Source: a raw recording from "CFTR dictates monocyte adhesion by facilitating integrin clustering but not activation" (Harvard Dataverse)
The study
The authors ask how CFTR, the channel mutated in cystic fibrosis, bears on monocyte adhesion and on the integrins involved. Its flow-chamber recordings cover three experiment days, with or without the chemokine CCL2 and with 0, 10 or 50 µM CFTR inhibitor.

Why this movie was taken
It is one of many fields recorded to compare these conditions; nobody chose it for what it shows, and it may be uneventful. Here monocytes (source not recorded for this assay) have CCL2 and 10 µM CFTR inhibitor (compound and timing not recorded); no addition during the movie is recorded. The paper describes a chamber coated with P-selectin and ICAM-1. Single view, greyscale transmitted light with DIC-like relief; no fluorescence, and integrins are not labelled. Dark bands at top or bottom appear to be the channel walls. Flow runs right to left (inferred); shear stress and time since perfusion began are unknown. 'Adherence' names the assay, not each cell's behaviour. 512 x 512 px, about 0.97 µm per pixel (inferred); 30 raw frames, 0.1 s apart (inferred), 0 to 2.9 s. Fixed contrast, no registration or shading correction. Cell density differs between fields.

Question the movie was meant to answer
With CCL2 and 10 µM CFTR inhibitor, which cells stay in place and which move under flow during this short recording?

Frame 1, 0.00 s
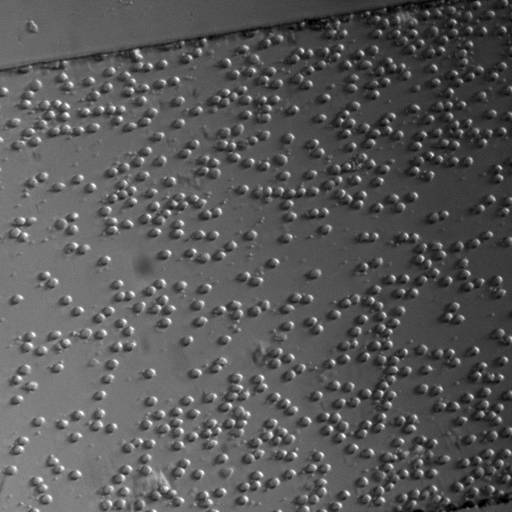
Monocytes are lying on the floor of a flow channel coated to mimic inflamed endothelium with P-selectin and ICAM-1. In other work, PSGL-1 on the monocyte binds P-selectin through fast, short-lived bonds that let the cell tether and roll. CCL2 acting on CCR2 then signals through G proteins to extend and cluster β2 integrins such as LFA-1 and Mac-1, whose bonds to ICAM-1 resist shear and arrest the cell. The experiment asks whether CFTR affects this step; here its channel is partly or fully blocked (the extent is unknown) while CCL2 is present.

Several hundred cells already occupy the surface, so this is an established population rather than first capture. Nearly all are compact and round, about 12 µm across, with no broad lamellae, as expected of cells that are rolling, newly arrested or merely settled. Many sit in pairs, clumps and short chains, more densely toward the inferred upstream side. Such chains could arise when bound cells catch passing ones through PSGL-1 and L-selectin, but crowding or pre-formed aggregates would look similar. Much smaller bodies between them may be platelets or cell fragments. A single frame cannot separate arrest from rolling; displacement over the next three seconds must do that.

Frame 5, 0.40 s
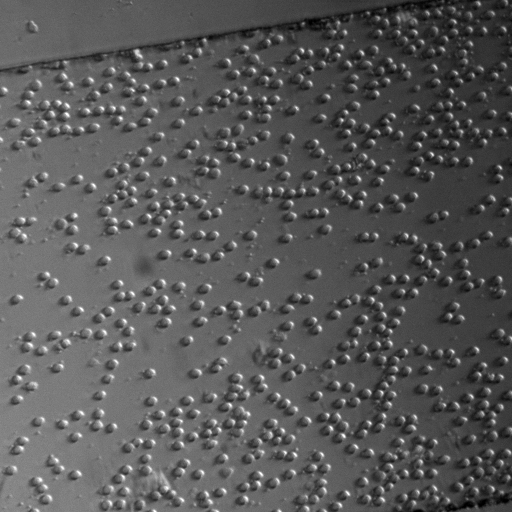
Nearly all the monocytes hold their places through these 0.4 s, including the branching chains toward the upstream side, which keep their spacing and shape. The simplest reading is firm attachment, probably through β2 integrins on ICAM-1, though nothing here identifies the bond. A cell carried freely in the stream would normally cross many cell diameters in this time, so this settled population is not simply being swept along.

A small minority is already moving downstream. In the lower upstream region one monocyte swings about 6 µm along the flank of a held neighbour, as a cell on a short-lived tether or one deflected by an obstacle would. Another, in the middle-downstream cluster, edges about 3 µm, and roughly ten more shift 1–2 µm, or 2.5–5 µm/s. Leukocytes on P-selectin in other work roll at such speeds (about 5 µm/s for mouse neutrophils at high shear, PMC4928115). Cells held by selectin alone could also look still under weak flow, and the shear is unknown. Stability with partial CFTR block therefore does not yet show whether CFTR influences integrin activation.

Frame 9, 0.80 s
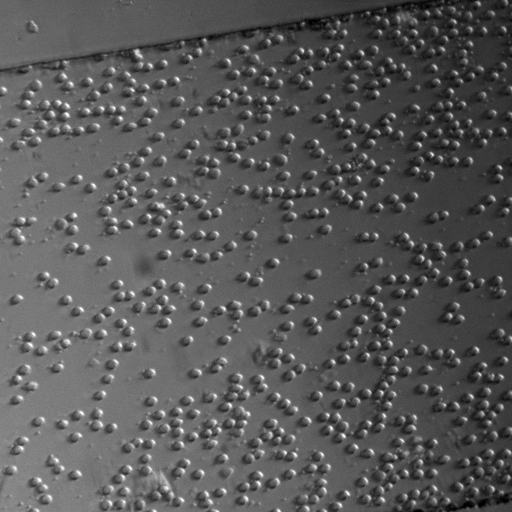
Most monocytes still resist the flow: the branching chains and isolated cells keep their positions and spacing, so steady attachment now extends over 0.8 s. Against this background, several cells clearly move. Within a crowded cluster in the middle-downstream part of the field, one monocyte travels about 11 µm downstream, close to a cell diameter, and comes to overlap a held cell, as if passing against or over it. Farther upstream, a cell beside a small group skips about 8 µm, nearly all of it between 0.5 and 0.7 s, and stops. Another in that half slips about 6 µm round the flank of a neighbour that stays put.

The cluster cell averages about 25 µm/s and the skip exceeds 40 µm/s, both faster than the slow rolling considered earlier but probably far slower than free flow. Weakly tethered cells whose P-selectin or cell–cell bonds break and re-form without integrin arrest would move this way; in other work, each tether that breaks lets a rolling neutrophil make a forward microjump (PMC4928115). Crowding could also brake an unbound cell. Their neighbours stay put, so the pull of the flow is not dislodging the settled population.

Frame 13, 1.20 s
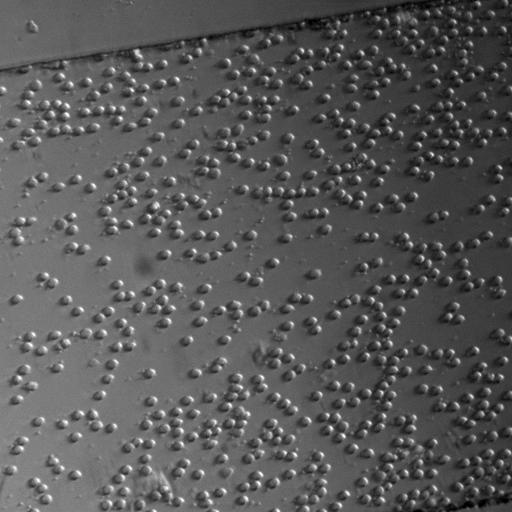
Nearly all the monocytes still hold against the flow, now through 1.2 s, and the upstream chains keep their branching pattern. The few mobile cells keep being stopped by their neighbours. In the dense lower upstream region, the monocyte that had been swinging along a held cell lets go after 1.0 s, skips about 15 µm within 0.2 s, and fetches up against the next held cell downstream. Nearby, another comes out from over a patch of debris, crosses about 5 µm within 0.1 s, and settles beside a stationary monocyte, where it moves only a further 2 µm or so. These skips and stops could be weak tethers breaking and re-forming, PSGL-1/L-selectin contacts with held cells, or simple obstruction.

Near the downstream end, another monocyte slips about 5 µm past a neighbour that does not move. The cell in the middle-downstream cluster, now bright where it overlaps a held cell, has advanced only a few micrometres, slower than before, as expected if bonds or crowding brake it. A pause this brief does not show integrin arrest, and one condition alone cannot reveal a CFTR effect.

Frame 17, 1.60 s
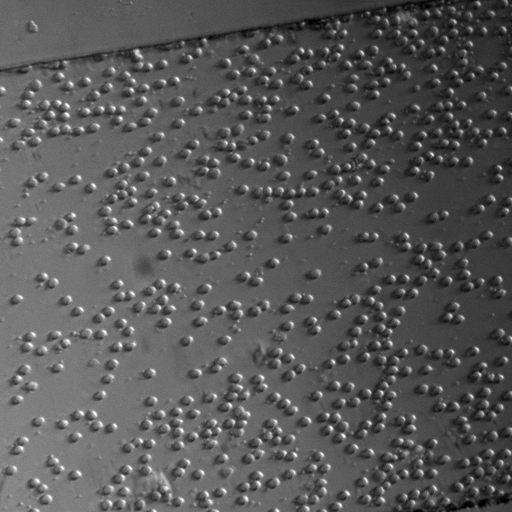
Nearly all the monocytes remain held against the flow, and the branching upstream chains keep their form cell for cell. With 1.6 s now observed, rolling at the few micrometres per second considered earlier should have carried a cell several micrometres, so it no longer fits most of this population. Stable attachment, probably through β2 integrins on ICAM-1, is more likely, although much slower creep, or cells resting under weak flow, cannot be excluded.

The mobile minority is still very small. The bright monocyte in the middle-downstream cluster edges about 5 µm farther and becomes hard to tell from its neighbours, as if coming down off a held cell on its downstream side. Held cells are probably braking it, by adhesion or by obstruction. In the lower upstream region, the cell that had skipped now works about 6 µm round the flank of the neighbour that stopped it, and in the downstream half another creeps about 2.5 µm toward a group of still cells. Neither movement dislodges a neighbour. Holding under partial CFTR block shows only that attachment persists here, not whether CFTR alters it.

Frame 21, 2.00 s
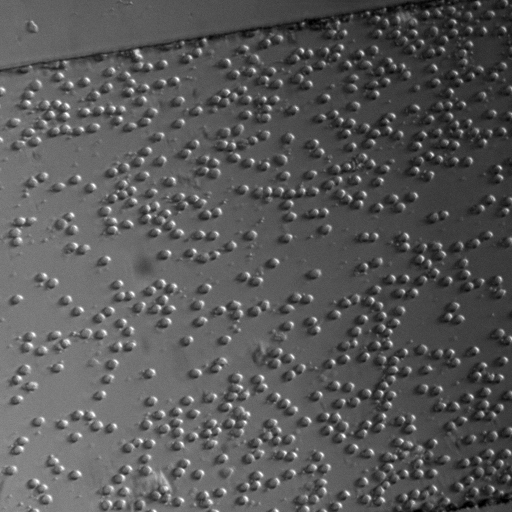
Most of the monocytes stay attached through 2.0 s, and the long upstream chains do not slide or break, so the settled state persists under flow. The clearest exception is in the lower upstream region. There, the monocyte that had been working round a stationary neighbour slips past it, moving about 10 µm downstream between 1.6 and 1.8 s, then carries on more slowly, by about 5 µm in the next 0.2 s.

Averaging about 50 µm/s, this skip is faster than the creeping seen elsewhere, and it is the same cell's second release from a held neighbour. A weak tether that breaks and then re-forms would fit, with PSGL-1 gripping P-selectin on the floor or L-selectin contacts holding it to the neighbour. A loosely resting cell slipping round an obstacle would look much the same. The neighbour it leaves does not budge, suggesting that it is held more firmly. In the middle-downstream cluster another monocyte makes a smaller skip of about 4 µm, mostly between 1.7 and 1.8 s. Mobility in this small minority therefore comes in bursts and slow stretches, with no sign yet of integrin arrest.

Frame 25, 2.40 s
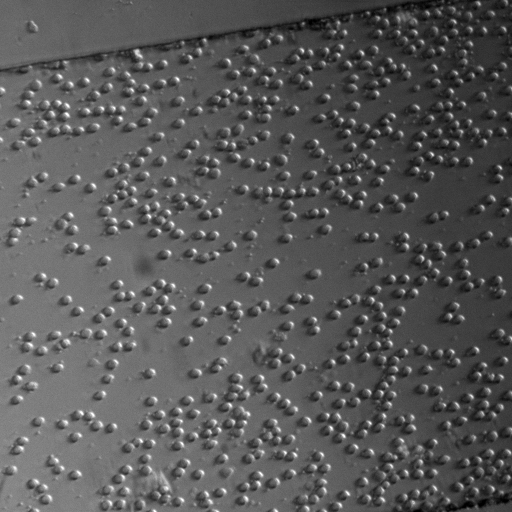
Weak or intermittent attachment still shows in a few monocytes, while nearly all the others, including the branching upstream chains, stay put through 2.4 s. In the lower upstream region, the cell that last skipped past a held neighbour creeps another 4 µm downstream. At about 10 µm/s it is slower than in its skip but not arrested. Bonds breaking and re-forming would fit, as would a loosely resting cell moving in slow flow close to the floor.

At the nearby debris patch, the monocyte that had lodged beside a stationary cell at 1.2 s breaks away after 2.2 s and moves about 10 µm in 0.2 s, round that cell's flank and in among the cells and debris beside it. Its stop of about a second was thus temporary too. At the downstream end, a cell beneath a small pair moves about 4 µm round a neighbour that does not yield, mostly after 2.2 s. Held and mobile cells therefore touch each other, and mobile ones both creep and jump. Their rarity cannot be credited to CCL2 or to CFTR block without the other conditions.

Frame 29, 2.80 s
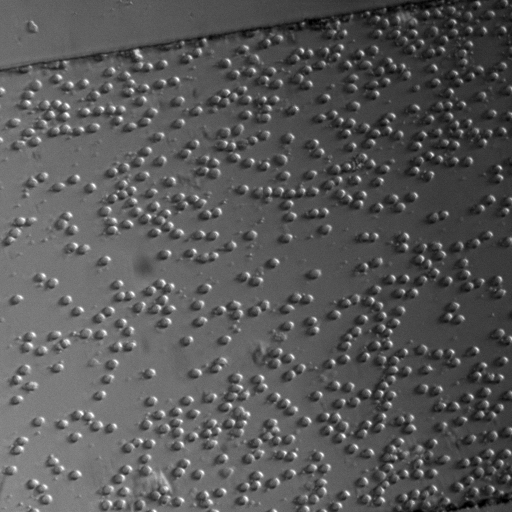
Nearly all the monocytes still resist the flow through 2.8 s, but the mobile minority keeps slipping past held cells. In the middle-downstream cluster a monocyte comes out on the downstream side and advances about 8 µm, mostly after 2.6 s. It is probably the bright cell followed earlier, in which case its stay against the held cells was only a pause.

Beside the branching chains upstream, a monocyte that had not moved detectably in 2.5 s lets go. It swings about 8 µm, partly across the flow, around a stationary neighbour by 2.7 s, then stays beside it. That path fits pivoting on a PSGL-1/L-selectin contact after a floor bond breaks, or deflection by an obstacle. It also shows that stillness for a couple of seconds is not proof of lasting arrest. A cell also moves about 7 µm out of the lower upstream debris patch, while the skipping cell nearby and one at the downstream end creep about 3–4 µm farther.

The held neighbours do not yield, consistent with firmer, perhaps integrin-based, attachment. Mobility therefore looks intermittent and limited to few cells; whether partial CFTR block alters that fraction needs the other conditions.

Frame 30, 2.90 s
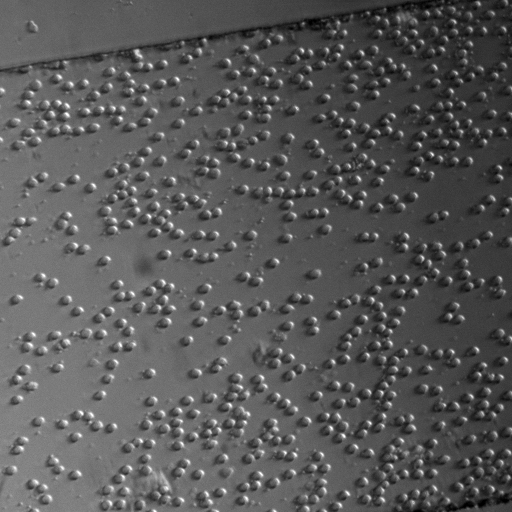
Nearly all the monocytes stay attached through this last 0.1 s, and the branching upstream chains keep their arrangement. The cell beside them that had swung round a neighbour also remains in place. The mobile cells are still mobile: in the lower upstream region the cell that skipped advances about 1.7 µm and its companion from the debris patch about 0.6 µm, while the cell leaving the middle-downstream cluster gains about 1.3 µm. Held monocytes a few cell diameters away show no measurable movement, so the same flow carries one set of cells and not the other.

Over 2.9 s, then, most cells hold while a few creep or skip, often pausing beside held neighbours. Stable attachment fits β2 integrin bonds to ICAM-1, whereas the mobile cells could have short-lived selectin contacts or simply be obstructed. Resting under weak flow remains possible because the shear is unknown. Attachment clearly persists with CCL2 and 10 µM inhibitor, but a CFTR effect can be judged only against the other conditions.

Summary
On P-selectin and ICAM-1, monocytes normally roll on short-lived PSGL-1 bonds until CCL2 signalling activates β2 integrins to arrest them (known from other work). Here roughly 600 round cells were already settled at 0 s, and nearly all held their places to 2.9 s, including the branching upstream chains; about nine in ten moved less than 0.3 µm. Only about 25 cells, some 4%, moved more than 2 µm, all broadly downstream and in different ways. In the lower upstream region, one monocyte travelled about 55 µm: it swung round a held cell, skipped 15 µm at 1.0–1.2 s, lodged against the next, slipped past it at 1.6–1.8 s and crept on. Another upstream cell slipped about 13–14 µm round a neighbour and slowed almost to rest on its flank. One monocyte beside the chains was motionless for 2.5 s, then let go and swung about 8 µm. Several downstream cells advanced about 4–6 µm, at roughly 1.5–2 µm/s, beside stationary neighbours, which is compatible with slow rolling. Held cells probably have integrin bonds, whereas the movers probably have weaker tethers, but the bonds were not seen and the shear is unknown.

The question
Partly answered. Most monocytes, isolated or in chains, stay in place, as comparing 0, 1.6 and 2.9 s shows. A minority move downstream: slow creepers, mostly in the downstream part of the field (0 to 2.9 s), intermittent movers in the middle-downstream cluster (0.4–0.8, 1.7–1.8 and 2.6–2.9 s), and skipping cells upstream (0.5–0.7, 1.0–1.2, 1.6–1.8 and 2.2–2.7 s). Cells creeping below roughly 0.1 µm/s would be classed as held, and identity in clusters is uncertain where cells overlap. Other fields of that day show that this one is not typical. In two fields without CCL2 or inhibitor, and in one with CCL2 and 50 µM inhibitor, about two thirds or more of the tracked cells moved at least 2 µm in 2.9 s. Two more fields of the present condition differed widely, with about a fifth moving in one and more than half in the other. Field, density or time since perfusion began therefore matters as much as treatment here, and this recording cannot show whether held cells are integrin-arrested, how long they stay, or what CCL2 or the inhibitor contributes.

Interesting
Several moving monocytes pivot round held cells and lodge beside or just downstream of them. This could be L-selectin/PSGL-1 contact, shelter from flow, or obstruction, and might help build chains. I am fairly sure of the pattern but not of its cause. Block L-selectin or PSGL-1, and compare with inert beads of similar size.

Slow, fairly steady creepers coexist with held neighbours only a few cell diameters away. They may have fewer or less clustered β2 integrins, or differ in CCR2 or CFTR activity; in other work CFTR-deficient monocytes clustered integrins poorly although activation was normal (PMC13685610). I am fairly sure of the motion and unsure of its basis. Record for minutes at known shear, block β2 integrins, label conformations with KIM127 and mAb 24, and image clustering as well.

Small bodies lie against many monocytes. If they are platelets, their P-selectin could bridge cells and imitate or strengthen adhesion; fragments are equally possible. Confidence is low. Stain for CD41 and compare platelet-depleted samples.

